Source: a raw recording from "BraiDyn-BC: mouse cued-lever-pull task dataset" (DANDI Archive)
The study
Water-restricted, head-fixed mice learned over 15 sessions to pull a lever with the right forelimb within 1 s of a tone and hold it for water, while the whole dorsal cortex was imaged. The collection was made to relate cortex-wide activity to movement and learning.

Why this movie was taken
It is one excerpt of many, not chosen for its content: training day 13, male VGluT1-Cre::Ai162 mouse VG1-GC#48, awake. GCaMP6s in excitatory neurons reports population calcium, imaged through intact skull. Olfactory bulbs top, visual cortex bottom, left hemisphere left. Left panel: blue-excited fluorescence, fixed contrast. Right panel: blue minus violet dF/F against each pixel's 25th percentile, -4.6% (black) to +31.7% (white); some blood-flow signal remains on vessels. 199 frames, 0-59.4 s, about 0.3 s each (9 raw frames averaged), so the 0.2 s tones are shorter than a frame. No spatial scale. Tones: 3.9, 8.1 (pull too short), 12.6, 16.8, 21.4, 25.7, 32.5, 38.9, 43.7, 48.2, 52.8 s (all others missed); no water given. Lever pulled: 8.7, 9.1-9.4, 28.5-28.8, 34.6-34.9, 55.5-56.0 s. Licks: 8.4-8.7, 26.4, 30.4, 31.5-34.8, 36.5-36.9, 37.6-38.1, 40.9-41.3, 55.5 s. Load-sensor movement was above session average in the 2 s bins covering 8-10, 26-42 and 56-58 s.

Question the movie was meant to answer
Does cortical activity change around tones, pulls, licks or body movement, and if so where and when?

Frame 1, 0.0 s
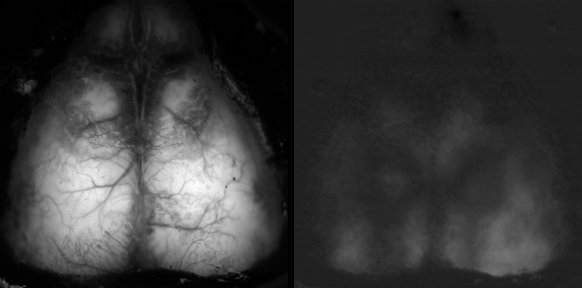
The dorsal cortex of an awake, head-fixed mouse is being watched through the skull, from frontal motor areas behind the olfactory bulbs, through somatosensory cortex, to retrosplenial cortex along the midline and visual cortex at the back. Excitatory neurons carry GCaMP6s, which brightens when spiking and synaptic input raise their calcium. Each pixel pools many cells and their processes, and the sensor's slow decay stretches brief bursts over a second or so. Long-range axons, callosal fibres, thalamic input and neuromodulators link these areas, so in other mouse studies movement and arousal often recruit much of the cortex together. The session asks whether a tone, a right-forelimb pull (driven mainly by left motor cortex), licking or body movement shifts this activity.

No tone, pull or lick has yet been logged, and the cortex is in a mostly quiet state with uneven spontaneous activity. Calcium is moderately raised in posterior cortex, most broadly in right visual cortex and its lateral border, with smaller patches in left visual cortex and beside the posterior midline. Frontal and most somatosensory cortex sit near baseline, apart from a faint medial band on the right. The posterior activity may be ongoing visual or internally generated drive; one frame cannot separate these.

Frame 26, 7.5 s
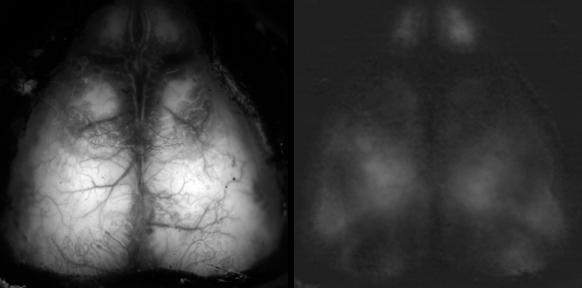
The cortex is cycling through large spontaneous patterns, largely symmetric across the midline, before any logged pull or lick. Visual cortex falls well below its resting level on both sides by 1.2 s, then surges abruptly at 3.0 s together with retrosplenial and medial motor cortex, to about 20% above rest on the left. Frontal cortex follows at 3.3-3.6 s as the posterior signal halves, so the wave starts posteriorly and medially. It precedes the 3.9 s tone, so the tone did not start it; a spontaneous wave or brief arousal shift is more likely. Somatosensory activity, already rising at 3.6 s, peaks on both sides around 4.5 s and outlasts frontal and visual cortex, which are low by 5.1 s; a tone contribution cannot be isolated.

After a lull at 6.3 s, excitatory cells in both somatosensory areas brighten again by 7.5 s, with weaker posterolateral activity. Callosal and shared thalamic input probably coordinate the hemispheres; in other mice ongoing activity is also largely bilateral (PMC6510533). The olfactory bulbs also swing from low to high, perhaps with sniffing, which was not measured. This precedes the 8.1 s tone and later pull; small preparatory movements could contribute, but left motor cortex shows no selective rise.

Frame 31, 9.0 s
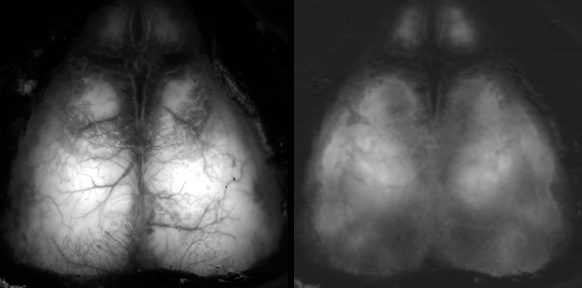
Excitatory cortex goes from a lull to broad, bilateral activation as the mouse hears the tone, licks and begins to pull. Medial and retrosplenial cortex sink to a low around 8.1 s, when anterolateral frontal cortex is already faintly brightening. By 8.4 s, as licking starts, calcium is clearly raised there, in lateral, probably orofacial, somatosensory cortex, and equally in limb and trunk somatosensory cortex. Frontal cortex leads by only about 0.2 s, less than one sample. Limb and trunk cortex then climbs highest, to about 20% by 9.0 s, with a weaker rise in visual cortex. Medial frontal cortex stays dimmer than its lateral neighbour on both sides.

The slight frontal lead and later limb growth fit licking and pulling commands joined by sensory feedback and rising arousal, but near-simultaneous onset leaves the order uncertain. In other mouse studies anterolateral motor cortex carries activity that prepares directional licking (PMC10620095). Tone and movement come too close together to separate, and the near symmetry argues against a purely right-forelimb signal. The brief midline and branching signal at 8.4-8.7 s follows the veins while the brain shows no measurable sideways shift, so a blood-flow change is likelier than neuronal firing.

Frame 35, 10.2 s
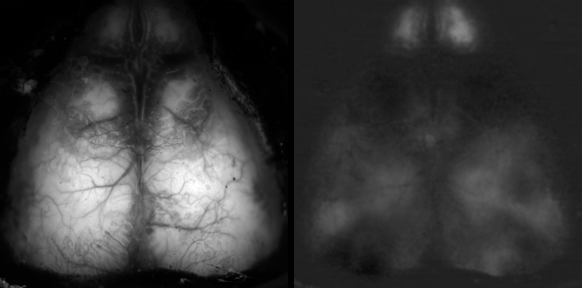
Excitatory activity peaks across the dorsal cortex during the main pull, then collapses within about a second of lever release. At 9.3 s, calcium is high from frontal to somatosensory cortex on both sides, somewhat more broadly on the left. That bias would suit a right-forelimb action, but the shared rise points to whole-body movement and arousal as well.

The cortex then quiets from front to back: frontal areas fade by 9.6-9.9 s, while posterolateral cortex and patches of visual cortex brighten to about 9.6 s before fading. Motor drive may end first, while sensory feedback or arousal outlasts it. By 10.2 s, frontal and left visual cortex are at or slightly below resting level, and right somatosensory and posterolateral cortex keep the most activity. So steep a fall is quick for GCaMP6s, so delayed blood-volume increase, incompletely corrected, may add to it. The olfactory bulbs peak around 9.6 s, later than most of the cortex, and have also lost about a third of their signal by 10.2 s, so they trail the cortical activation here.

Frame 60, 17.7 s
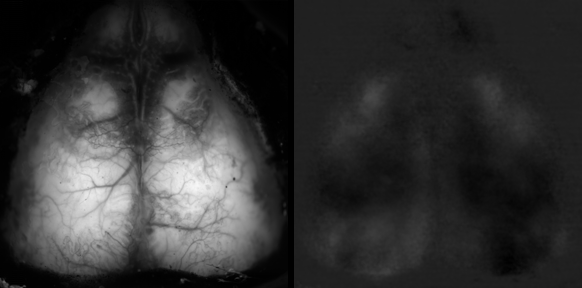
With the pull over, excitatory activity first returns at the back: visual and posterolateral cortex rebound on both sides to about 10-15% at 10.8 s, with weaker hindlimb or trunk activity, while frontal cortex stays at rest. No pull or lick is logged then, so lingering arousal or visual input is a better guess than motor drive. Somatosensory cortex is nearly at rest by 11.4 s and well below it by 12.6 s, while visual cortex is raised, most on the right.

The missed 12.6 s tone is followed by at most a faint frontal rise, and calcium is low almost everywhere at 13.8 s. Frontal and retrosplenial cortex recover by 15.3 s. At 16.8 s, in the sample where the next tone falls, frontal, medial motor and retrosplenial cortex jump together to about 6-9% on both sides. The jump is mostly gone within 0.6 s and no pull follows. It could be a tone response, but the 12.6 s tone produced nothing similar. A second, weaker bilateral anterolateral frontal rise is starting at 17.7 s, perhaps an unexecuted plan or spontaneous activity.

Visual cortex is asymmetric, the higher side switching from right to left. The olfactory bulbs decline over several seconds, more slowly than cortex, perhaps as sniffing wanes.

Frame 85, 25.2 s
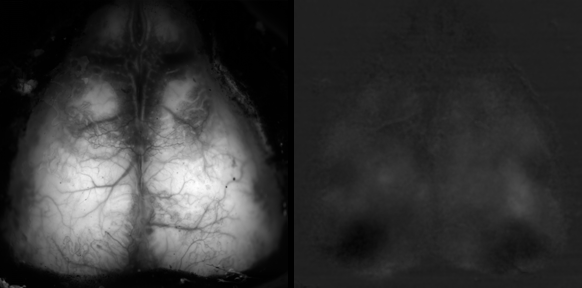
Without a logged pull or lick, and with body movement not above average, excitatory cortex keeps moving through large, mostly bilateral patterns. Visual cortex is raised on the right and low on the left at 18.9 s, reversing the earlier asymmetry. By 20.1 s, anterolateral frontal and retrosplenial cortex are both raised while visual cortex is well below resting level on both sides, probably reflecting opposed spontaneous networks. This stronger frontal rise falls between tones, weakening the unexecuted-plan reading at 17.7 s.

Frontal cortex is already low at 21.6 s, just after the missed 21.4 s tone. GCaMP6s decays slowly, so that fall probably began before the tone. Bilateral somatosensory activity peaks at 24.0 s, late for a direct tone response; small unlogged movements or arousal could drive it. It largely fades by 25.2 s, leaving visual cortex low. The olfactory bulbs now swing within about 1–1.5 s, so their earlier slow decline is not a fixed pace.

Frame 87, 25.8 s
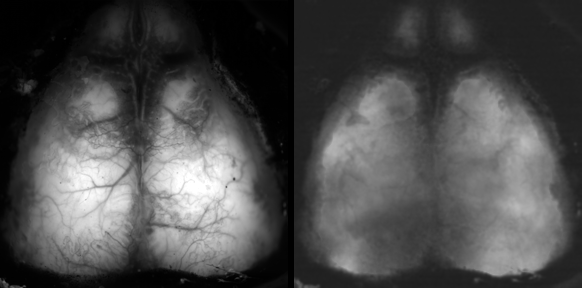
Excitatory neurons across almost the whole dorsal cortex become active together within about 0.6 s, ending the lull. By 25.5 s calcium is already up on both sides, more on the right, and strongest in a right posterolateral somatosensory patch that was faintly active beforehand. By 25.8 s anterolateral frontal and lateral, probably orofacial, somatosensory cortex have risen further. Right visual cortex swings from below rest to clearly raised, while medial left visual and adjoining retrosplenial cortex lag. The olfactory bulbs rise too.

The tone comes at 25.7 s, so the rise probably started before it, though it falls near or within that 0.3 s sample and could have boosted the later growth. No pull is logged, and the next lick comes at 26.4 s. Above-average body movement is logged from the 26 s bin, so arousal or movement onset is a likelier common driver. Lateral frontal and orofacial activity could also include lick preparation, as before the earlier pull.

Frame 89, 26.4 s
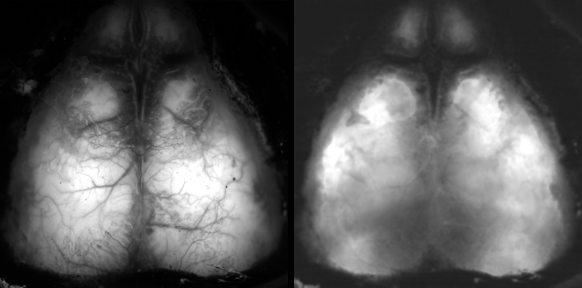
Excitatory activity that began as a broad rise keeps growing in parallel across frontal, motor and the whole somatosensory cortex. From 25.8 to 26.4 s calcium climbs by about 8-14% on both sides in anterolateral frontal, lateral, probably orofacial, and limb and trunk somatosensory cortex alike, and orofacial cortex is the most active at nearly 30%. The frontal and orofacial areas are already strong at 26.1 s, before the logged 26.4 s lick. Retrosplenial and adjoining medial visual cortex rise least, while lateral visual cortex remains raised. Medial frontal cortex again stays below its lateral neighbour, on both sides.

The 8.4 s activation was similarly shared between frontal, orofacial and limb areas. Its return without a logged pull suggests that it belongs to general movement, licking included, rather than the lever action. Growth before the lick fits preparation or unlogged jaw, whisker or limb movement, with sensory feedback possibly adding later. The 25.7 s tone may have promoted this growth, but earlier missed tones evoked nothing comparable, so arousal or movement state probably matters too. Faint midline signal along vessels is probably blood flow.

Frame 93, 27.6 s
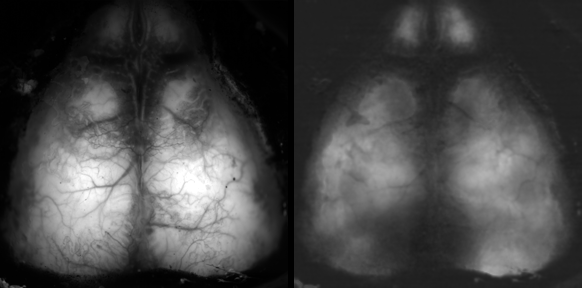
Excitatory activity leaves frontal cortex first, while orofacial, limb and trunk somatosensory cortex stay near their peak, and then subsides across the dorsal cortex. Right anterolateral frontal cortex is still strong at 26.7 s, alongside right lateral somatosensory cortex. By 27.0 s the frontal signal is fading, while the right, probably forelimb, somatosensory region and adjoining motor cortex exceed the display range, with a weaker counterpart on the left; orofacial cortex has barely fallen.

No pull is logged, but body movement is above average in this bin, so limb or postural feedback is a likely driver. The right bias could reflect left-limb movement, which the lever would not register; limb movement itself was not tracked.

By 27.6 s frontal cortex has dropped to about a third of its peak, while limb somatosensory cortex keeps more than half and right posterior visual cortex stays active. This repeats the front-first decline after the earlier pull, so that sequence does not require lever release. Vessels now stand out dark, so blood-volume change may exaggerate the fast fall. The olfactory bulbs peak at 27.0-27.3 s, shortly after most of the cortex, and then dim more slowly.

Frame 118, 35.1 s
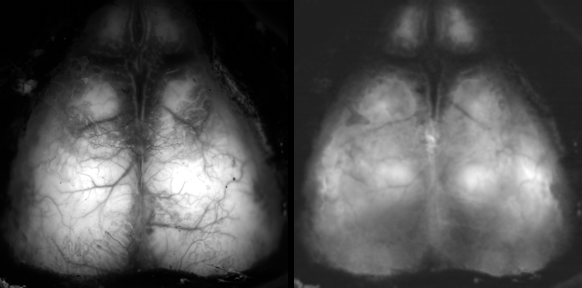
Excitatory cortex stays broadly active through a long period of strong body movement that contains two pulls and a licking bout. At 28.8 s, during a pull without logged licks, calcium is raised mainly in limb and trunk somatosensory cortex on both sides. By 29.1-29.4 s, after lever release and about a second before the next lick, motor, lateral somatosensory and orofacial cortex have roughly doubled, with a smaller frontal rise. Left motor cortex shows no selective rise, and body movement is nearly four times its session average, so whole-body movement and its feedback are a better explanation than a right-forelimb command.

From 30.0 to 31.5 s lateral, probably whisker, somatosensory cortex is the most active area and is stronger on the left, about 25% against 19%, which unilateral whisker or facial movement could produce. Activity stays high in the gap before the 31.5-34.8 s bout and slowly wanes during it, so it does not simply track licking. Retrosplenial and medial visual cortex remain near rest. The 32.5 s tone adds no obvious activation at 32.7 s.

By 35.1 s, just after another pull, paired medial somatosensory patches, probably hindlimb or trunk, brighten strongly, as does right lateral somatosensory cortex. Visual cortex and the olfactory bulbs recover too, suggesting that whole-body movement and arousal joined the pull. A midline signal along the large vein lasts through the licking bout, so it probably reflects blood flow.

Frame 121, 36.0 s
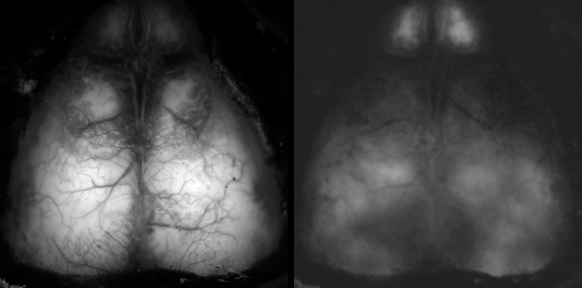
Excitatory cortex winds down within about a second of the pull and licking bout ending, again from the front. Anterolateral frontal cortex is already fading by 35.4 s and is near rest by 36.0 s, with its right lateral edge slightly below. Right lateral somatosensory cortex also drops early, consistent with lost orofacial drive after the last lick at 34.8 s.

The paired medial somatosensory patches, probably hindlimb or trunk, outlast these areas. The right patch fades faster, so by 36.0 s the left is the most active cortical site. Feedback from the right side of the body may persist, but limb movement was not tracked. Right posterolateral cortex also keeps moderate activity, while retrosplenial and medial visual cortex sink toward rest.

This third front-first decline occurs within a period of above-average body movement, though 2 s bins could hide a pause. Blood-volume increase may steepen it. The midline vein signal, present throughout the licking bout, is largely gone by 35.4 s. The olfactory bulbs peak at 35.7 s, about half a second after most of the cortex, and have begun to dim by 36.0 s, so they lag the activation rather than ignoring it.

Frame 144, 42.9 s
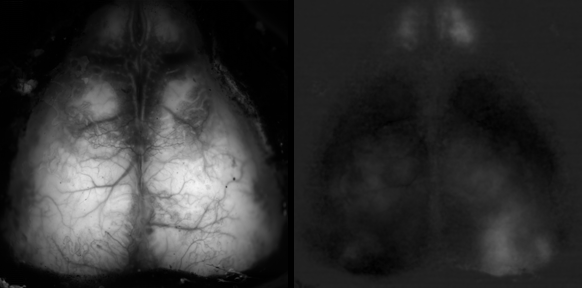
Excitatory cortex is active during two further lick bouts and quiets after each, without a pull. In the first (36.5-38.1 s) the front does not lead: left visual and lateral somatosensory cortex brighten at 36.6-36.9 s, while anterolateral frontal cortex is only just leaving rest as licking begins. Frontal and lateral, probably orofacial, somatosensory cortex are raised on both sides by 37.2 s, so here their activity follows lick onset, as movement feedback or arousal would. Retrosplenial and medial visual cortex stay low. By 38.4 s activity leans posteriorly, strongest in left visual cortex. The missed 38.9 s tone brings no visible rise: at 39.6 s frontal and anterior somatosensory cortex are below rest.

Frontal cortex is still low at 40.5 s, 0.4 s before the next lick, so any preparation must be brief or weak. Frontal, orofacial and limb cortex then rise together, and are broadly active by 41.7 s, suggesting postural movement or arousal accompanied licking. By 42.9 s most of the cortex is below rest, as body movement is no longer above average.

Visual activity has meanwhile switched to the right hemisphere, which licking does not explain. The olfactory bulbs dim and recover alongside cortex.

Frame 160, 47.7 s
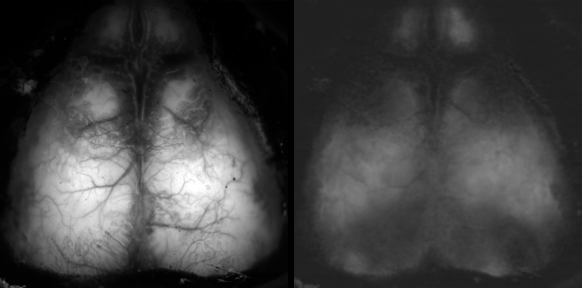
Excitatory cortex runs through another spontaneous sequence with no logged pull or lick and no above-average body movement, ending in broad somatosensory activation. Right visual cortex peaks focally around 43.8 s while lateral frontal and lateral somatosensory areas stay below rest. Both visual cortices then brighten together at 44.7-45.0 s, the right still stronger, before the balance tips to the left at 46.2 s and lateral right visual cortex falls below rest by 46.8 s. One-sided visual activity is thus layered on activity the hemispheres share.

A weak bilateral frontal rise at 44.4 s, 0.7 s after the missed 43.7 s tone, is gone by 45.3 s. It resembles the small frontal rise at 17.7-18.0 s, so a faint tone response or unexecuted plan remains possible, but other missed tones lacked it and similar rises occurred without tones.

Somatosensory cortex then brightens modestly on both sides by 46.8 s and strongly by 47.7 s, before the 48.2 s tone. Anterolateral frontal cortex rises less than it did around licking; whisking or arousal is a plausible driver, since the load sensor might miss facial movement. The olfactory bulbs recover too.

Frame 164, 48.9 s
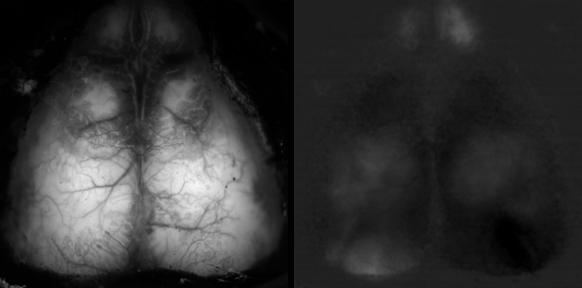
Excitatory cortex shuts down the broad somatosensory activation within about a second, without a logged pull or lick or above-average body movement. Somatosensory calcium is still high on both sides at 48.0 s. By 48.3 s frontal cortex is already near or below rest, while paired medial somatosensory patches, probably limb or trunk, and posterolateral cortex fade more slowly and are only faintly raised by 48.9 s. This front-first decline now occurs without a logged action, so it may be a general way cortical activation ends, which weakens my earlier idea that it marks motor drive stopping.

The 48.2 s tone falls close to the drop and brings no cortical rise. Tone-related suppression is possible, but GCaMP6s decays slowly, so firing probably fell earlier; blood-volume increase may steepen the decline.

Visual cortex splits again, with a focal left patch brightening as lateral right visual cortex sinks far below rest. The olfactory bulbs stay raised, dimming more slowly than cortex.

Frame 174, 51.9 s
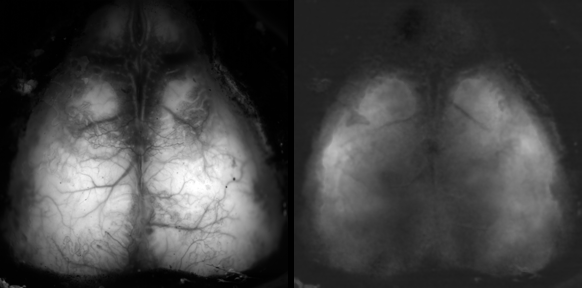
Excitatory neurons across nearly the whole dorsal cortex switch on together within about 0.6 s, after a quiet stretch of shifting patterns. By 50.4 s limb and trunk somatosensory cortex falls well below rest on both sides while visual cortex rises, mainly on the right. That activity shrinks to a focal right visual patch at 51.0 s, and posterolateral visual cortex is far below rest on both sides by 51.3 s.

By 51.9 s calcium is high on both sides, strongest in anterolateral frontal and lateral, probably orofacial, somatosensory cortex. Medial parietal and retrosplenial cortex rise least. The rise precedes the 52.8 s tone, with no logged pull, lick or above-average body movement. An arousal shift or unlogged jaw or whisker movement is a likely driver, so a frontal-orofacial pattern alone does not show that the mouse licked. Vessels stay dark, so blood flow alone does not explain the rise.

The olfactory bulbs fall by 51.0 s and are still near or below rest at 51.9 s, so they do not rise with the cortex at its onset.

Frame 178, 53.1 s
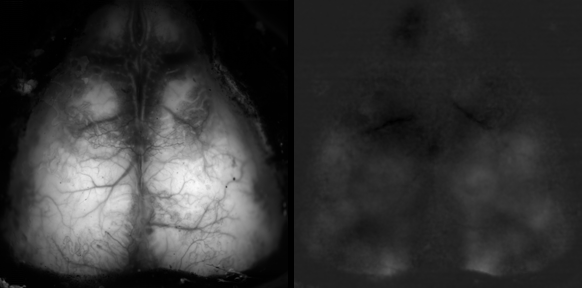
Excitatory cortex ends its broad activation within about 0.6 s, again from the front, and the missed 52.8 s tone brings no broad rise. Calcium peaks around 52.2 s in anterolateral frontal and lateral, probably orofacial or whisker, somatosensory cortex. Frontal cortex is already fading by 52.5 s, while lateral somatosensory cortex stays high and a right posterolateral patch brightens. Because the decline starts before the tone, waning arousal or an unlogged facial movement is a likelier cause than tone-driven suppression.

By 53.1 s, frontal and adjoining medial motor cortex are below rest, most on the left, leaving faint somatosensory patches. Dark vessels suggest blood-volume increase steepens this fall. Paired spots at the posterior medial visual border outlast it; they may be visual activity, but large veins or motion at that edge could contribute.

The olfactory bulbs brighten only at 52.2 s, mainly on the right, then fade with cortex, so they join this activation late.

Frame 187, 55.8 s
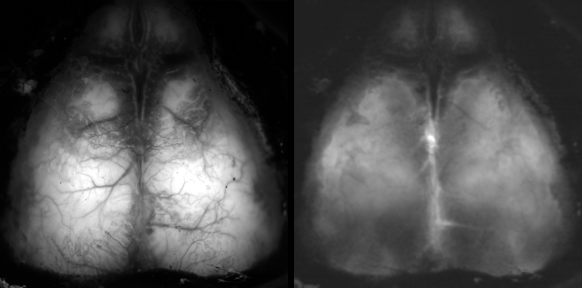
Excitatory cortex goes from a deep lull to broad bilateral activation as the mouse licks and pulls again. Before the lull, lateral, probably orofacial, somatosensory cortex brightens alone on both sides to about 8% at 53.7 s, with little frontal activity. This follows the missed 52.8 s tone by 0.9 s, but no lick is logged, so unlogged jaw or whisker movement is as likely as a late tone effect. By 54.6-54.9 s most cortex is below rest, with a focal low in left, probably limb or trunk, somatosensory cortex.

At 55.2 s anterolateral frontal and lateral orofacial cortex brighten on both sides, joined faintly by retrosplenial cortex, just before the 55.5 s lick and pull. This fits preparation or unlogged early movement, although the same pattern arose at 51.9 s without an action. By 55.8 s, mid-pull, calcium is high through frontal and somatosensory cortex, with visual cortex weaker. Left motor cortex again shows no selective rise, so shared movement and arousal probably dominate. The pull starts 2.7 s after the tone, suggesting self-initiation rather than a direct tone response. The midline flash follows veins, as around earlier licking and pulls, so is probably vascular.

The posterior visual spots shift laterally by 54.6 s, making fixed veins a less likely source, though edge motion remains possible.

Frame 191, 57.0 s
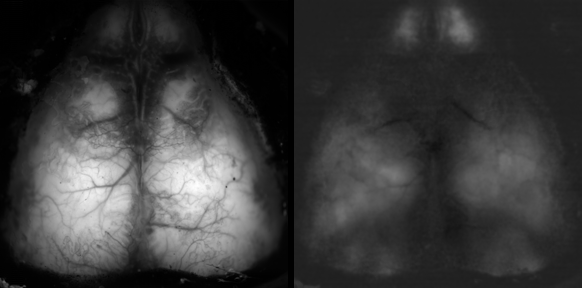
Excitatory activity spreads from the frontal-orofacial pattern around pull onset to limb and trunk somatosensory cortex, which starts about 0.2-0.3 s later, then fades within about a second of lever release. Calcium in these somatosensory areas is highest at 56.1-56.4 s, as the pull ends, slightly more on the right in forelimb cortex, while orofacial cortex remains high too. This suits limb and postural feedback combined with GCaMP6s lag, more than a right-forelimb signal alone.

Frontal cortex fades first again, nearing rest by 57.0 s. Left medial somatosensory cortex, probably hindlimb or trunk, outlasts its right counterpart, as after the 34.9 s pull but not after the first pull, when the right lasted longer. Lingering right-body feedback could explain this, since movement is above average in the 56–58 s bin, but limbs were not tracked. Posterior visual patches briefly strengthen on both sides around 56.4 s, after frontal decline begins.

The midline flash is gone by 56.4 s and frontal veins then darken, so blood-volume increase probably steepens the fall. The olfactory bulbs peak around 56.7 s and dim by about a third by 57.0 s, trailing the cortex, perhaps through sniffing.

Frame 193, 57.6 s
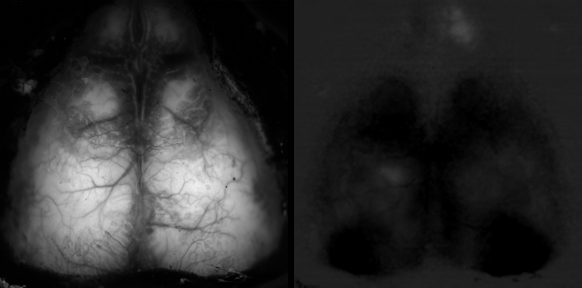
Excitatory cortex drops from residual post-pull activity into a deep bilateral lull within about 0.6 s, with no tone, pull or lick logged. Frontal cortex slips below rest by 57.3 s, and visual cortex falls from slightly raised to below rest almost as early. By 57.6 s posterolateral visual cortex is among the lowest areas on both sides, while somatosensory cortex is only back near rest. The decline is therefore not a simple front-to-back sweep, as my earlier "front-first" wording implied: frontal and visual networks shut down around somatosensory cortex.

A shared fall in arousal or thalamic drive probably coordinates the hemispheres. Such a steep drop is fast for GCaMP6s, so blood-volume increase probably deepens it. The small left medial somatosensory patch, probably hindlimb or trunk, still outlasts its surroundings, consistent with lingering limb feedback.

The olfactory bulbs now fall too, the left to near rest while the right stays raised, so shared sniffing drive alone does not explain their signal.

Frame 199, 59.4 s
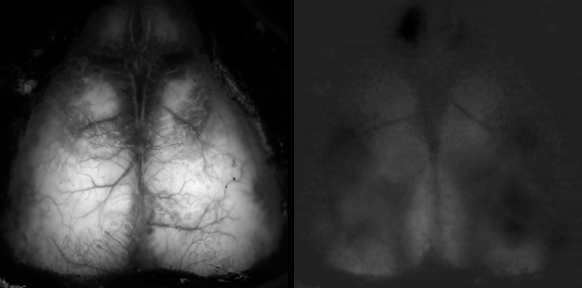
Excitatory cortex rebounds from its post-pull lull into a medial pattern, with no tone, pull or lick logged and body movement no longer above average. The lull deepens at 57.9 s in frontal and visual cortex, then lifts sharply by 58.2 s; clearing blood-volume signal may add to that speed. The left medial somatosensory patch fades by 58.5 s, fitting waning limb feedback.

Retrosplenial cortex then brightens on both sides, slightly more on the left, followed by frontal and medial motor cortex from 58.8 s. The midline vein stays dark between the two retrosplenial bands, so this is unlike the vascular flashes during pulls. Lateral somatosensory cortex stays low, suggesting an internally driven medial network rather than renewed orofacial or limb input. Right posterolateral visual cortex dips again at 58.8 s, but both visual areas are raised by 59.4 s, so visual cortex need not oppose the frontal-retrosplenial pair, as I suggested at 20.1 s.

The left olfactory bulb falls far below rest as cortex recovers, again uncoupled.

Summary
Excitatory neurons across the dorsal cortex work as linked, mostly bilateral networks, probably coordinated by callosal, thalamic and arousal inputs. In quiet stretches their calcium keeps shifting between somatosensory, visual and frontal-retrosplenial cortex, sometimes abruptly, as in the visual-retrosplenial surge at 3.0 s and the posterior rebound at 10.8 s. Broad activations interrupt this. Some accompany licks, pulls or body movement (8.4-9.6, 25.5-27.6, 28.8-35.7, 55.2-56.7 s), and others have no logged action (3.0-3.6, 47.7, 51.9 s).

Around actions, frontal, orofacial, limb and trunk cortex start within about 0.3 s of each other, close to the sampling limit; limb and trunk cortex usually peaks 0.3-0.6 s after frontal cortex, as expected if sensory feedback joins motor drive. Activity then collapses within about a second, frontal cortex often first and somatosensory cortex last (36.0, 57.0 s); blood-volume increase probably steepens the fall. After the last pull the cortex enters a deep lull at 57.6-57.9 s, then retrosplenial and medial frontal cortex rebound by 59.4 s.

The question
Partly. Activity rises around most licks, all pulls and the above-average movement periods, across frontal, orofacial and limb cortex of both hemispheres. Frontal and orofacial cortex rise before or with licking at 8.4, 26.1 and 55.2 s, but after lick onset at 36.5 s, and about a second before the 30.4 s lick while body movement is strong. The 28.5-28.8 s pull begins with limb and trunk activity and becomes broad by 29.1-29.4 s. No pull gives a selective left motor signal; in other mice, too, widespread bilateral activity precedes movement (PMC8324299). The ten missed tones give no consistent rise: averaged, the cortex does not exceed chance in any area, including posterolateral cortex. Only the 16.8 s tone coincides with a brief frontal-retrosplenial jump, and similar ones occur without tones (20.1 s). Pulls, licks and movement overlap, and 51.9 s shows the frontal-orofacial pattern without any logged action, so one minute cannot separate their contributions or establish cause.

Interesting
1. Left medial somatosensory cortex, probably hindlimb or trunk, outlasts its right counterpart after two pulls (36.0, 57.0 s), but the right lasts longer after the first (10.2-10.8 s). Lingering feedback from whichever side of the body is still moving could explain this. Confidence is low. Track all limbs on video, map the patch by touching each limb, and average across pulls.

2. The olfactory bulbs trail cortex-wide activation by about 0.3-0.6 s (correlation about 0.73), peaking as frontal cortex already fades (35.7, 56.7 s). In quiet stretches the link is weak (about 0.37), and at 59.4 s the left bulb is far below rest as medial cortex recovers. Another session of this mouse shows a similar lag, while one without licks shows no relation. Sniffing that accompanies movement could explain it, but blood flow or motion could contribute. Record breathing, compare the violet channel, and block each nostril in turn.

3. Visual cortex often favours one hemisphere in quiet stretches (18.9, 43.8, 46.2 s), yet the two sides mostly rise and fall together (correlation 0.67 in quiet stretches; 20.1, 25.2, 44.7 s). In other mice, monocular visual cortex is also less bilateral than expected (PMC6510533). Each eye's own input, local spontaneous activity or stray light could drive the difference. Record pupils and eye position, repeat in darkness, and silence one visual cortex.

